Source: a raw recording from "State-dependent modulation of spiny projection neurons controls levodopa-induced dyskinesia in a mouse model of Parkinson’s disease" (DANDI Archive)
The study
Acute sagittal slices of dorsolateral striatum from unlesioned, 6-OHDA-lesioned and lesioned, levodopa-treated mice are stimulated electrically to compare acetylcholine release and its control by dopamine D2 receptors.

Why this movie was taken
One of many recordings made to compare these states; not chosen for what it shows. Male wild-type C57BL/6J mouse, one-sided 6-OHDA lesion, made dyskinetic with levodopa, slices cut 24-48 h after the last dose (off-state). Virally expressed GRAB-ACh3.0 brightens with extracellular acetylcholine; two-photon, 920 nm. Four columns are separate trials at Slice1Roi1, aligned on the stimulus: no drug, 50 nM dopamine, 10 µM quinpirole (D2 agonist), 10 µM sulpiride (D2 antagonist), the last three filmed 13, 23 and 30 min after the first. Washout is not stated; the field can shift between trials. Top: fluorescence, lightly smoothed. Bottom: dF/F against each trial's pre-stimulus mean, more smoothed, -10% (black) to +54% (white), background not subtracted. Same contrast across columns. One 1 ms, 0.3 mA pulse at 2.9 s, electrode about 200 µm away, outside the field. 39 frames, 0 to 7.586 s, about 0.2 s each, scanned line by line, so a straight band in the first post-stimulus frame can be scan timing. 0.173 µm per pixel. No motion or bleaching correction.

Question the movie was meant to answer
Does the sensor signal change after the pulse, where and for how long, and does this differ between baths?

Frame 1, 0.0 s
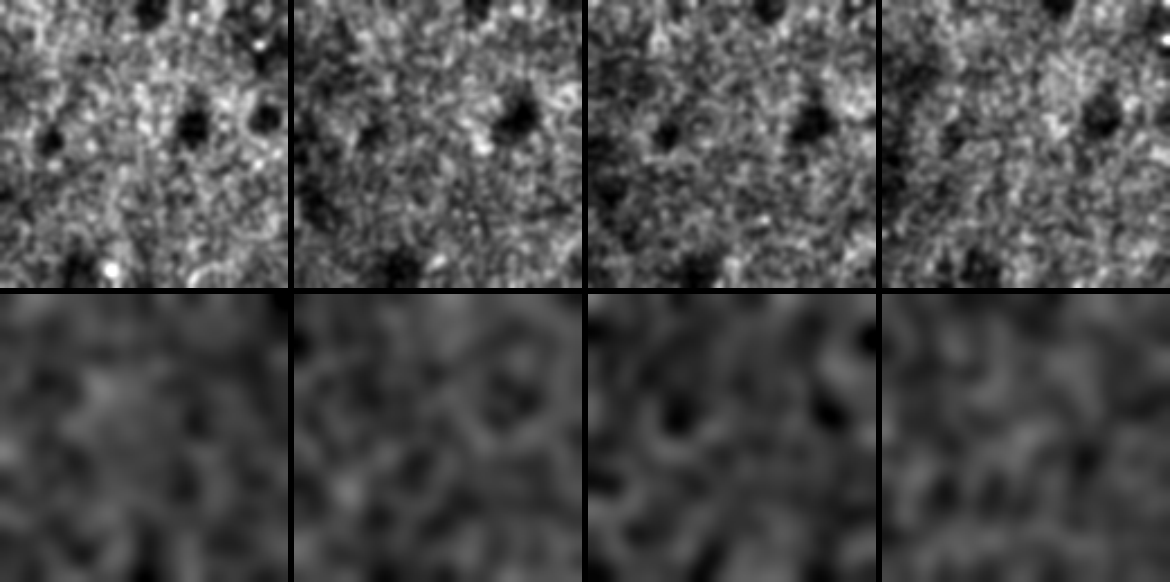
Acetylcholine in this slice of dorsolateral striatum comes mainly from cholinergic interneurons, a few percent of striatal neurons whose dense axons fill the neuropil among the spiny projection neurons. They typically fire spontaneously, even in slices, and acetylcholinesterase clears what they release quickly. Dopamine normally restrains them through D2 receptors, which slow firing and, through Gi/o signalling, reduce calcium entry and release at their terminals. Here 6-OHDA should have removed most dopamine axons, and levodopa has since exposed the receptors to repeated dopamine surges. The pulse will test how much acetylcholine the local axons release. Dopamine and quinpirole ask whether D2 receptors can still suppress it; sulpiride asks whether any residual D2 tone remains to be lifted.

The tissue is now at rest, before the pulse. GRAB-ACh3.0 labels a fine, continuous mesh of membranes, probably dendrites and axons, interrupted by dark profiles that are probably unlabelled cell bodies, processes or small vessels. In all four baths the sensor sits about 3 to 6% above its own pre-stimulus mean, evenly apart from patchy noise. Because every bath shares this offset, it probably reflects the start of illumination rather than acetylcholine. The sensor is brighter without drug, but bleaching or focus could explain that, and since each trial has its own baseline, dF/F cannot compare resting acetylcholine between baths.

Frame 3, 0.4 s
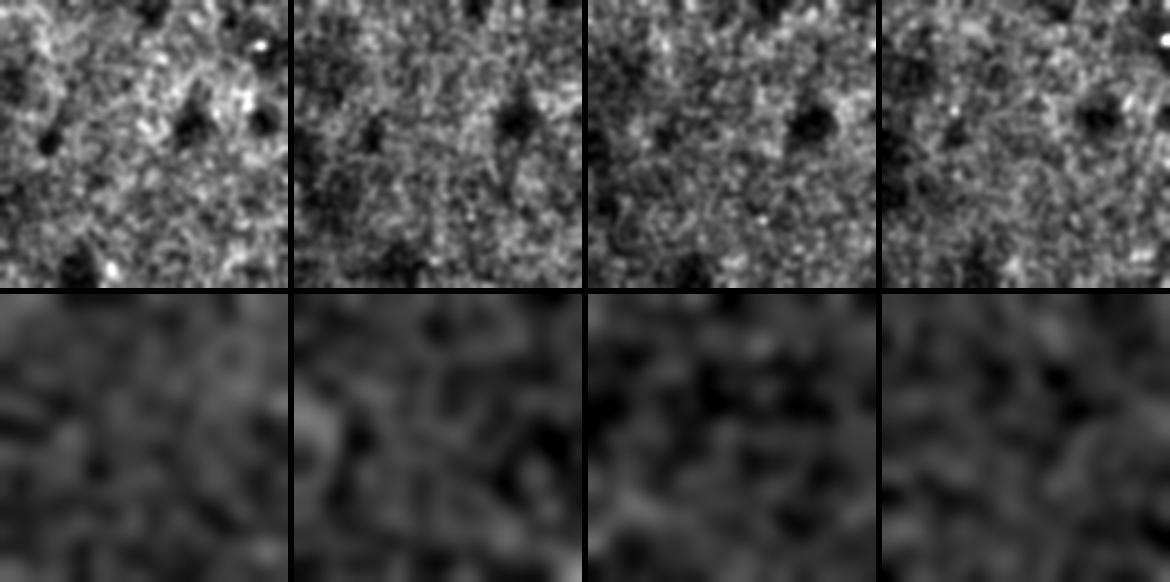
The cholinergic axons produce no detectable coordinated release in any bath over this 0.4 s of rest. The sensor dims by about 1 to 4% of baseline in all four baths together, which fits bleaching or settling under the laser better than falling acetylcholine, because D2 activation and D2 blockade should not move resting release the same way. Patches of dF/F brighten and dim on top of this without persisting or spreading: the brighter patch at the edge of the dopamine field was absent 0.2 s earlier, and quinpirole's dips beside the dim profiles have given way to dips elsewhere.

A quiet record does not mean silent interneurons. In other slices they fire at a few spikes per second, and faster than normal in dyskinetic mice off levodopa (PMC12187130). If they fire out of step, their small releases would probably blend into a steady tone that each trial's baseline removes. Sulpiride shows no spontaneous burst here either, but so short a window cannot show whether D2 tone is absent. This flicker sets the level that an evoked response must exceed.

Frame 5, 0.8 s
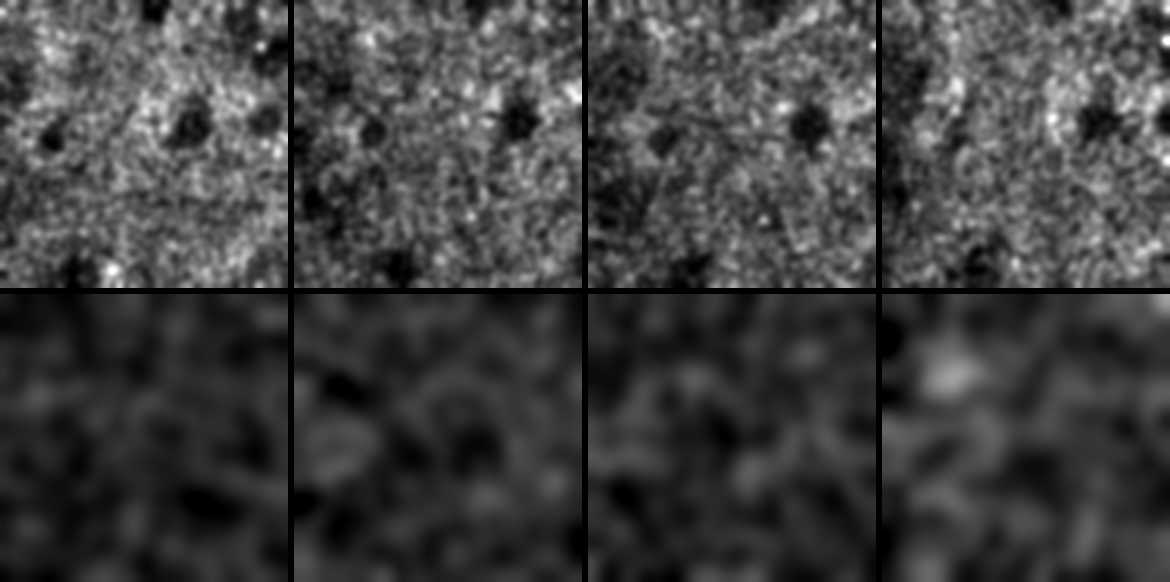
Under sulpiride, the neuropil brightens before any pulse. A patch about 3 to 4 µm across, absent 0.2 s earlier, rises to nearly 30% above baseline, and weaker, uneven brightening lifts the whole-field average by about 3% while the other three baths stay flat or keep settling towards baseline.

One possibility is spontaneous acetylcholine release: a cholinergic interneuron spike could invade many branches of its axon at once, and the sensor responds quickly enough to rise within one frame. Blocking D2 receptors could favour such release if some dopamine tone survives the lesion, but one event in one trial cannot show that. A small shift or focus change is the main alternative, because the patch borders a dim region, deep dips lie beside it, and tissue around the dark profile has also brightened. Release should fade over the next frames while the structures stay put; displacement should leave paired bright and dark edges or vanish abruptly.

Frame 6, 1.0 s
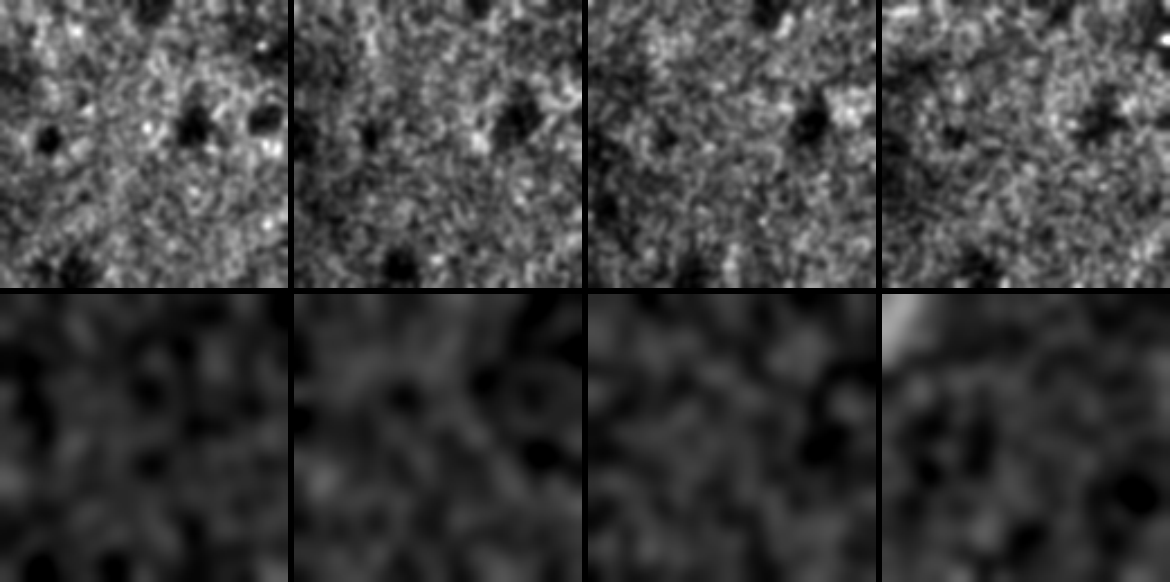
The sulpiride patch has largely gone after 0.2 s, which does not yet separate acetylcholine release from tissue movement. A faint residue, about 5% above baseline, remains where it stood at nearly 30%, and the weaker brightening across the neuropil has collapsed. After stimulation in other slices this sensor takes 0.9 to 3.7 s to decay (PMC9363114), which would favour movement, but striatum is rich in acetylcholinesterase and the speed of clearance in this slice is not yet known.

A new bright patch of similar strength sits at the field's corner, over a dim baseline where displacement could also raise dF/F. The small dark profile in the sulpiride field is clearer than it was 0.2 s ago, which could be refocusing, although the larger profile has not moved measurably. Two neighbouring patches in successive frames could be separate local releases or one brief disturbance of the tissue. Nothing here shows that lifting D2 inhibition triggered release. The other baths remain at rest.

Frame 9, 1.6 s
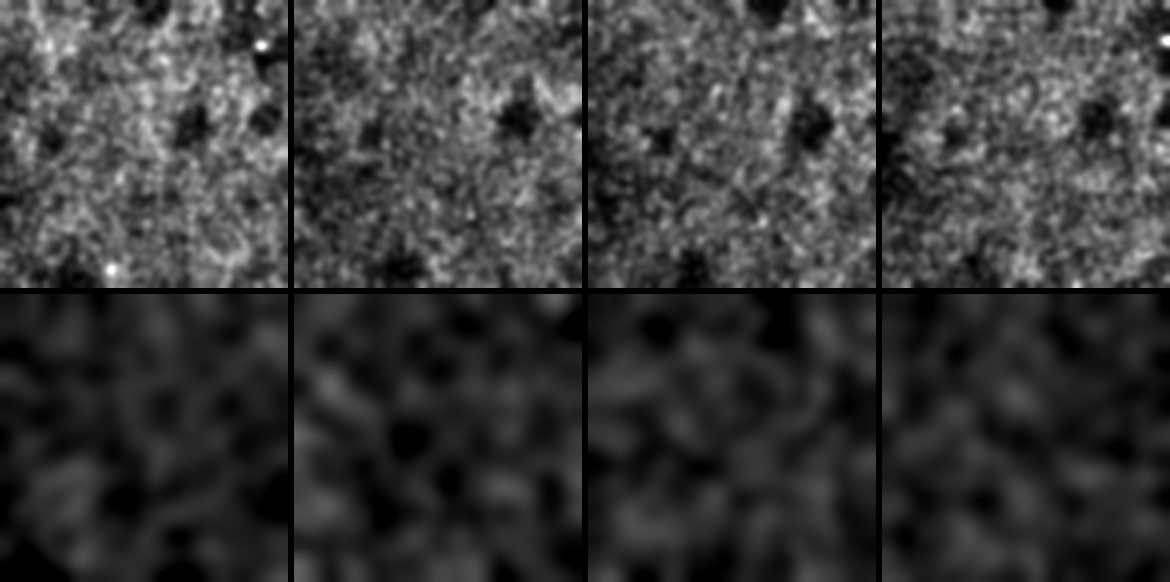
The cholinergic axons still show no coordinated acetylcholine rise in any bath. Under sulpiride, the corner patch falls from about 30% to 7% above baseline within 0.2 s, is gone by 1.4 s and does not return. That rapid fade without spread could be acetylcholine being cleared locally or a brief shift that reversed, so its origin stays open. Sulpiride neuropil then flickers no more than the other three fields, with patches that neither persist nor spread.

D2 blockade therefore causes no repeated bursts in this stretch. That could mean little dopamine tone survives the lesion, or that the interneurons keep firing out of step, below what this sensor resolves. A few small bright puncta without drug stay put with no matching dF/F rise, so they are probably fixed bright membrane or autofluorescence rather than release sites.

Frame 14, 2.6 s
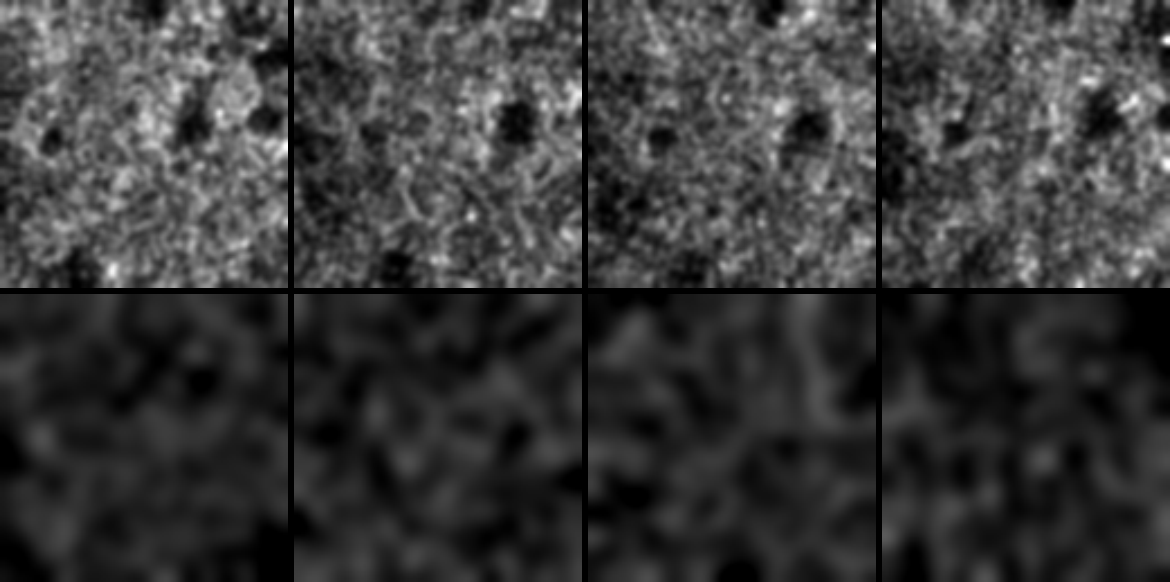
The cholinergic axons remain without a detectable coordinated acetylcholine release in all four baths, up to the last moments before the pulse. Patches of dF/F, including the streak under quinpirole at 2.6 s, replace one another within a frame or so, and sulpiride does not repeat its 0.8 s brightening. The interneurons may still be firing out of step, so this bounds synchronous release rather than total activity.

The same pair of dark profiles recurs in every bath, displaced by about 2 µm without drug, so the pulse will probably test largely the same patch of neuropil and its axons each time. Without drug, the upper bright punctum has almost vanished at 2.6 s while a paler rounded profile appears nearby. With no spreading dF/F rise, a small focus shift is likelier than signalling. A real evoked response should rise across much of the neuropil together.

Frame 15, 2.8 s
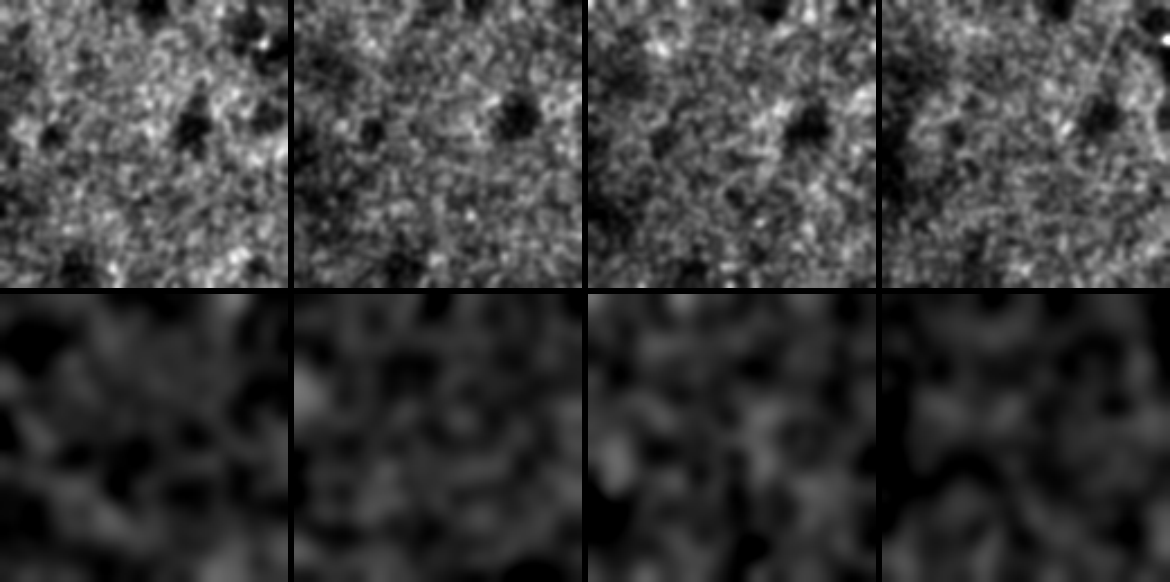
The cholinergic axons still show no coordinated acetylcholine release in any bath, so the terminals go into the pulse from the same apparent rest. Quinpirole and dopamine neuropil each gain a few brighter dF/F patches, but these are separate, mixed with dips and comparable to earlier flicker. The pulse comes about 0.1 s after this frame's label, so the lines scanned last could in principle already follow it. No bath brightens in a straight-edged band along any side, and the field averages stay within about 1% of the preceding second, so nothing here can be assigned to evoked release.

Without drug, the upper bright punctum has returned beside its dark profile and the pale rounded profile has faded, both within 0.2 s. Such a reversal supports a small focus shift over signalling. The main dark profile remains in all four fields, so largely the same tissue is about to be tested.

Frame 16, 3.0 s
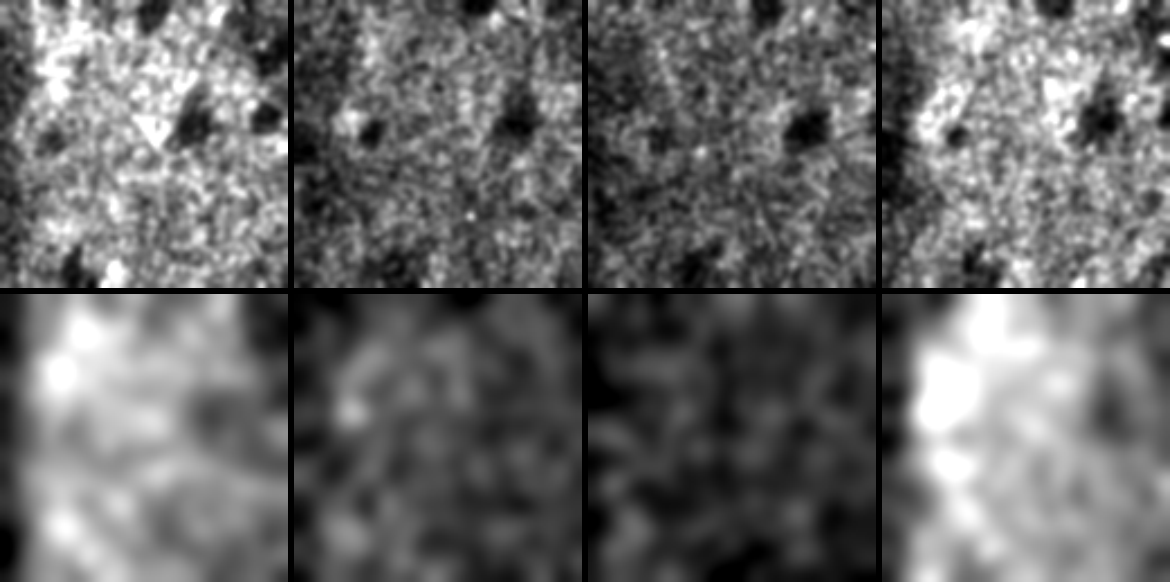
The pulse has made the cholinergic axons release acetylcholine together, and D2 activation strongly curbs it. Without drug and under sulpiride, GRAB-ACh3.0 brightens by about 30% and 36% across the neuropil within one frame, while the dark profiles stay in place, so movement cannot explain it. The straight unresponsive strip along one edge was probably scanned before the release; the next lines rise to about 45 to 50% within roughly 50 ms, and later lines catch the signal already falling. The gradient across the field is therefore mainly time, not denser axons beside that edge. The main dark profile responds less, probably because it holds little sensor.

Dopamine neuropil makes the same response at about a third of the size, with the same onset and fall. Quinpirole leaves at most a trace, 2 to 3%, without a clear onset. D2 receptors probably act through Gi/o to limit calcium entry at the terminals, so this brake still works after lesion and levodopa. The large sulpiride response in the last trial argues against simple rundown. It exceeds the no-drug response by a fifth in dF/F but only a tenth in added brightness, over a dimmer baseline, so residual D2 tone is not established.

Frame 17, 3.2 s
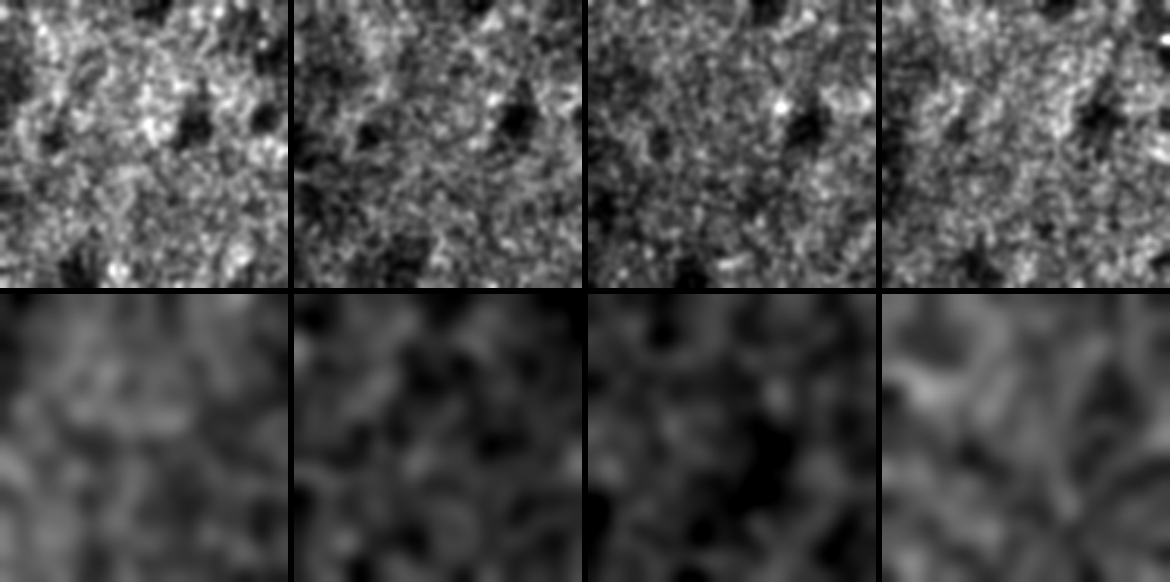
Acetylcholinesterase is probably already clearing the evoked acetylcholine, with no sign that release continues at the same rate. Without drug and under sulpiride, the sensor loses about two-thirds of its rise in 0.2 s, leaving most of the neuropil about 10% above rest. The fall is close to exponential, with a time constant near 0.15 s, faster than the 0.9 to 3.7 s reported for this sensor in other slices (PMC9363114), so clearance here is brisk. The strip of neuropil scanned too early at 3.0 s now stands about 10% above rest as well, so its axons and sensor work like the rest. The main dark profiles remain, so focus loss is unlikely to explain the decline.

Sulpiride and no-drug neuropil keep the same fraction of their rise, about a third. D2 blockade therefore does not visibly slow clearance. Dopamine neuropil also falls to just under a third of its smaller response, 2 to 3% above rest, so D2 activation scales release down without reshaping it. Quinpirole shows no delayed response, so D2 activation reduces release rather than postponing it over this interval.

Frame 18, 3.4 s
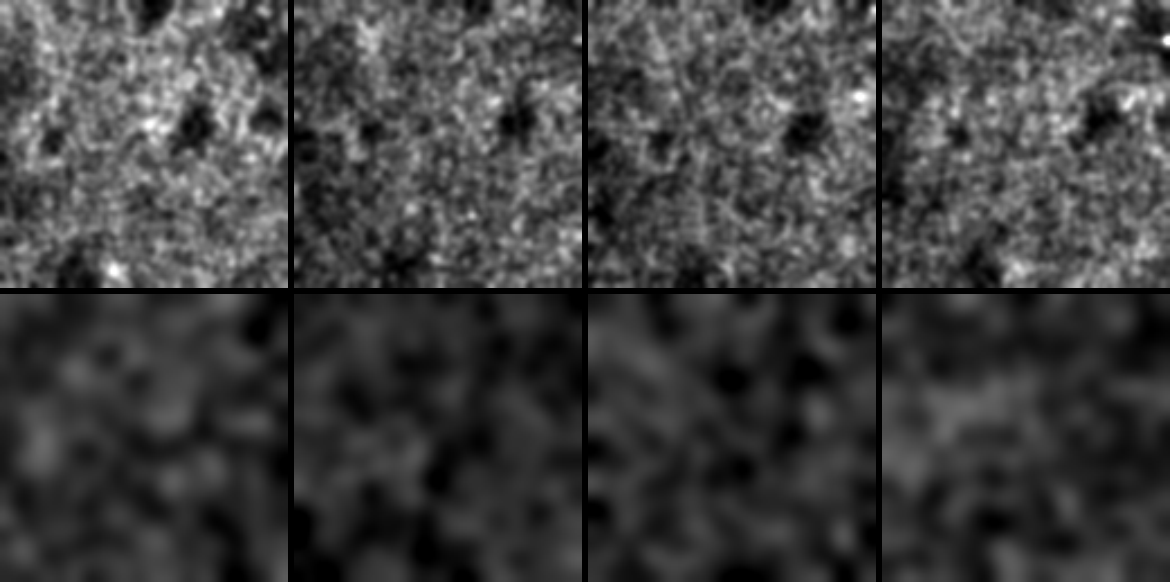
Acetylcholine in the neuropil is almost back to rest about half a second after the pulse, as acetylcholinesterase would be expected to achieve once the axons stop releasing. Without drug and under sulpiride, the broad residue of 3.2 s has faded to about 3% above rest and broken into patches close to the earlier flicker, while the dark profiles stay in place. Each step of 0.2 s has removed roughly two-thirds of what was left, so one steady clearance process can account for the whole tail, which could include acetylcholine still leaving the sensor.

Sulpiride and no-drug neuropil have reached the same level despite sulpiride's larger start, so any prolonging effect of D2 blockade is small at most. Sulpiride keeps a weak raised area, but one frame cannot separate it from noise. Neither trial shows a second wave, so one pulse did not visibly set off recurrent release. Dopamine and quinpirole neuropil remain within flicker, further evidence that D2 activation suppressed release rather than delaying it.

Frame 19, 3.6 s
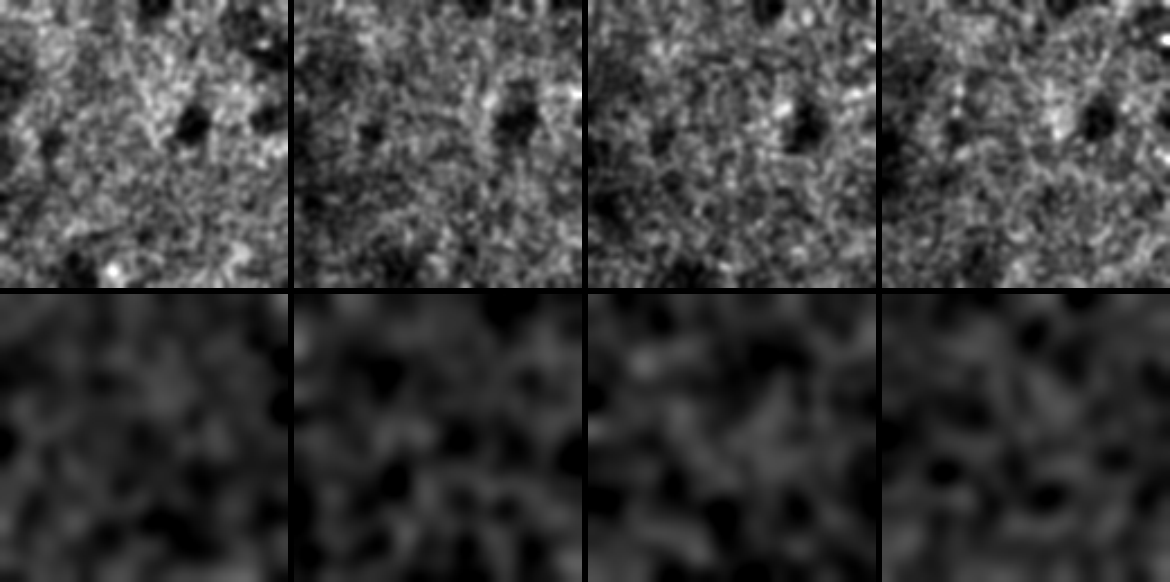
Acetylcholine in the neuropil is at or very near rest in every bath, about 0.7 s after the pulse. The residue without drug has sunk to about 1% above the level just before the pulse. Under sulpiride the weak raised area has broken up and the field average is about 2% above, a difference too small for one trial to interpret. D2 blockade therefore does not clearly prolong the response, so clearance, probably by acetylcholinesterase, keeps pace even with the larger apparent peak.

Quinpirole neuropil gains a weak patch beside the main dark profile, where the bordering membrane has also brightened, but it is no stronger than earlier flicker and resembles a small shift more than delayed release. Dopamine neuropil stays quiet. No trial shows a rebound or a clear dip below its level just before the pulse. A pause in interneuron firing can follow an excitatory burst in normal slices, but it is lost in dyskinetic mice off levodopa after thalamic stimulation (PMC12187130), so none may be expected here; a brief one could also be too small to detect because the resting acetylcholine level is unknown.

